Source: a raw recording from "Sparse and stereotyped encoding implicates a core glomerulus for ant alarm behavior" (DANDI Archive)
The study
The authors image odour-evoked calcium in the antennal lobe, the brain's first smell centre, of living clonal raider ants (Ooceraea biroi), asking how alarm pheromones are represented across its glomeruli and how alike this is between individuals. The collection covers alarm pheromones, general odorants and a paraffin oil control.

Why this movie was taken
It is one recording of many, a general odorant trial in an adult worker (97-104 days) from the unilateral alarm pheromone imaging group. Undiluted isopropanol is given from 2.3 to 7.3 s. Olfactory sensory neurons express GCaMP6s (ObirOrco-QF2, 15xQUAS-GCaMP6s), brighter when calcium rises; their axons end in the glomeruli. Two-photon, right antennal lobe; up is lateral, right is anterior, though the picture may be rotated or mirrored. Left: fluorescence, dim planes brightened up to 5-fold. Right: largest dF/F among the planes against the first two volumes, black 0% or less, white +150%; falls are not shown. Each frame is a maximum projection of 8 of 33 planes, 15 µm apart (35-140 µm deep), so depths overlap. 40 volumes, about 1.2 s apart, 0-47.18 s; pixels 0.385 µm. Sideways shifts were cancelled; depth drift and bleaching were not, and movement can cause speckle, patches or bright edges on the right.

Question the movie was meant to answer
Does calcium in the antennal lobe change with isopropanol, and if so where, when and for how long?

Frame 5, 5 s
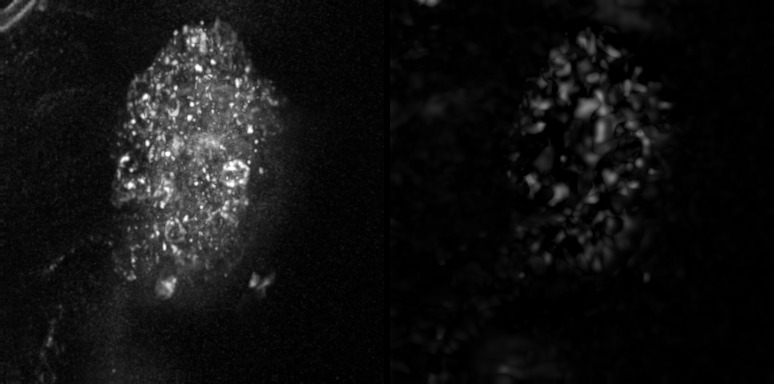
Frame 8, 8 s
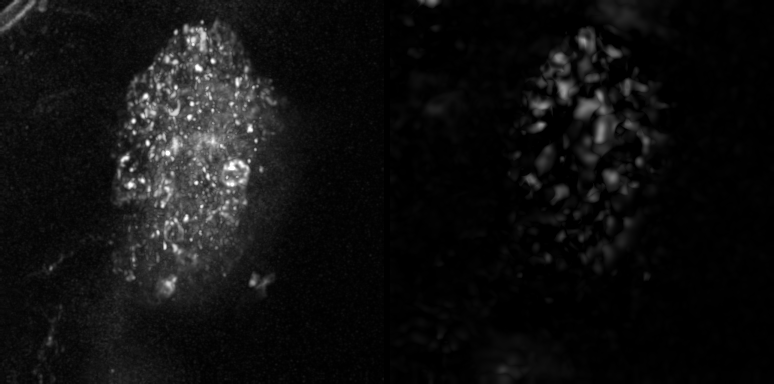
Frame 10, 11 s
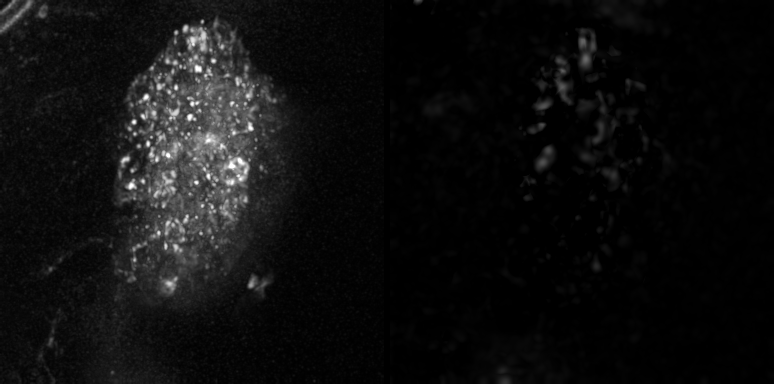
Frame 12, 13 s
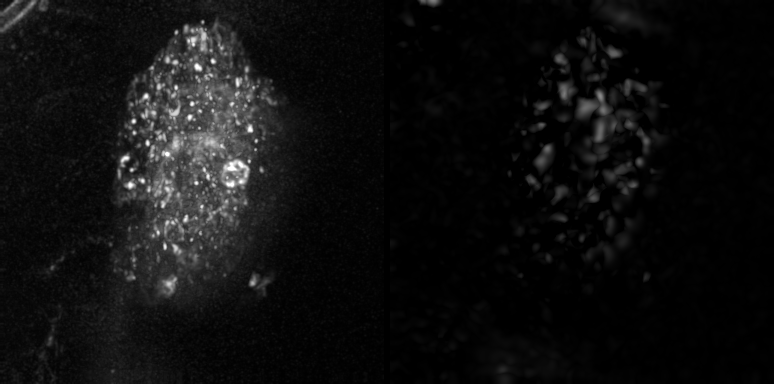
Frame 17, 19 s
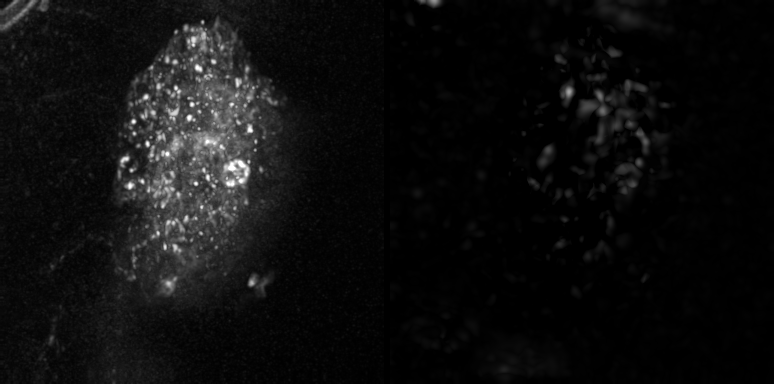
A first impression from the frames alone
Lateral sensory terminals follow the isopropanol pulse and are barely recreated by later displacements. The frames show these patches appearing mainly at 5 s, one volume after the first displacement. They strengthen until odour offset near 7 s, survive the partial return at 11 s and fade by about 19 s. Later outbreaks at 28 and 41 s light the centre and ring side strongly, but most of these sites only weakly or not at all. Inference: they report odour-evoked calcium in several sensory inputs. The decay over many seconds is probably slower than GCaMP6s alone and suggests lingering alcohol or prolonged firing.

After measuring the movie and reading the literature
Isopropanol briefly excites outer smell-centre inputs in ants
In one ant, 16 of 17 bright patches at the outer end and one side of the brain's first smell centre brightened during a five-second isopropanol puff more than tissue movement predicts and mostly faded within seconds, so most are probably a real smell response, though no blank-air or solvent control could be checked.

The decisive negative control, paraffin oil, was not among the movies offered, and neither was a repeat isopropanol trial. What follows rests on comparisons within this recording and with five others.

Isopropanol reaches the ant between 2.3 and 7.3 s, and at about 3.6 s the antennal lobe image abruptly changes pose. Many bright patches appear; some are calcium and some are tissue moving through the focal planes. The projection and rectified dF/F can make compact patches from a depth shift, so this had to be tested.

The 17 patches at the lateral end and left flank behave differently from the other 34. They lag by about one volume, peak at odour offset, and 16 of 17 halve between 8.9 and 13.2 s. When a similar pose recurs later, 14 of 17 stay below one third of peak, against 9 of 34 elsewhere. Moving the dividing line weakens this contrast in some settings (3 of 12 not significant). Three sites do not follow the rule.

Movement alone explains them poorly. Sixteen of 17 exceed a pose model that never saw the odour frames, while 0 and 1 of 17 exceed it in two held-out later windows. During 13-23 s pose is nearly steady while the signal halves. Against this, 25 of 34 other sites also exceed the model. Either the response is broad, or the first movement has a pose the model lacks; the odour poses do lie slightly outside its range. Only 11 of 17 sites show a raw coarse rise.

Both other isopropanol ants have lateral onset patches that mostly do not recur (10 of 10, 8 of 9). Three pheromone movies do not show the cluster, but each has a few onset patches. In this ant one lateral site answers 4-methyl-3-heptanone more strongly than isopropanol and decays far more slowly. The cluster is therefore not isopropanol-specific, and slow decay is not peculiar to isopropanol. Its cause (vapour, firing, indicator or drift) is untested.

The source paper could not be opened. Its follow-up reports very broad isopropanol responses in young ants and a steep fall by two months at 48%, and says a panel including isopropanol gave robust responses earlier. Calcium outlasting an odour in sensory axons is known in flies.

Most of these patches are probably an ordinary odour response, separated from movement about as far as an eight-plane projection allows. The contrast with the follow-up's two-month-old ants involves a different concentration and cohort and is not a contradiction.

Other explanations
(a) Depth or tilt displacement alone for most lateral sites, about 15%. For: onset coincides with displacement; the dF/F panel turns out-of-plane movement into compact patches; elsewhere patches follow pose (R2 0.93); sites elsewhere also exceed the model; 6 of 17 lateral sites lack a raw coarse rise. Against: decay at near-constant pose; 16 of 17 excess in the odour window only; repeat in two ants.
(b) Valve or air-pulse artefact, about 5%, overlapping (a). Against: pheromone pulses change the image little at frames 4-6 (correlation 0.98-0.99) and isopropanol pulses more, in this ant (0.94-0.95) and two others (0.95-0.98); the ranges nearly meet in ant 687 (0.97-0.98). A solvent-specific mechanical or irritant effect is not excluded.
(c) Response restricted to lateral inputs, about 15%, as a narrower version of the main explanation. Against: 25 of 34 other sites exceed the pose model; and in the two other isopropanol ants coarse brightness elsewhere rises as much as or more than laterally at frame 4 (6.1 vs -2.8%; 3.8 vs -4.2%).
(d) Slow decay: lingering vapour, prolonged firing, indicator saturation, or slow depth drift. Cannot be separated.

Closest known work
Nearest: PMC11265976 (opened). Same species, transgenes and volumetric imaging. 48% isopropanol 'frequently generated very broad responses across large portions of the AL in young but not old ants', with a >57-fold fall in mean response by two months; motion-artefact trials were excluded. Same: broad isopropanol signal in sensory axons, and motion as a confound. Differs: here 97-104 days and undiluted; no lateral cluster or isopropanol decay in the passages read. Left as new: only the site-by-site separation of response from movement in this recording.
PMC5960692 (opened): Drosophila receptor-neuron axons show calcium outlasting odour offset, including a panel with 1-propanol. Same: post-stimulus axonal calcium. Differs: fly, dilute odours.
PMC4735300 (opened): some odorants give prolonged tonic receptor firing, others return to baseline in 2-6 s. Same: a possible cause of slow decay. Differs: Drosophila electrophysiology, other odorants.
PMC13733831 (opened): no matching text.

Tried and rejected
Non-negative factorisation gave an odour-locked lateral component, near zero by 19 s, beside pose-locked ones; support only. Frame-to-baseline correlation was rejected as a pose measure because calcium, bleaching and movement all lower it. A first pose model (four axes plus squares) predicted 10% laterally and fitted that group less well (R2 0.75); replaced by the held-out three-axis version, which predicts 5% and so favours my reading more. Corrections: a check labels its held-out windows f24-26 and f35-40, but the code used frames 23-27 and 34-40. My first statement that pheromone trials lack the lateral patches was too strong; the per-site check found one site driven strongly by 4-methyl-3-heptanone, and 3 of 17 sites above half their isopropanol value with that odour and 1 of 17 with 6-methyl-5-hepten-2-one at frames 5-9. Some of these are low-amplitude.

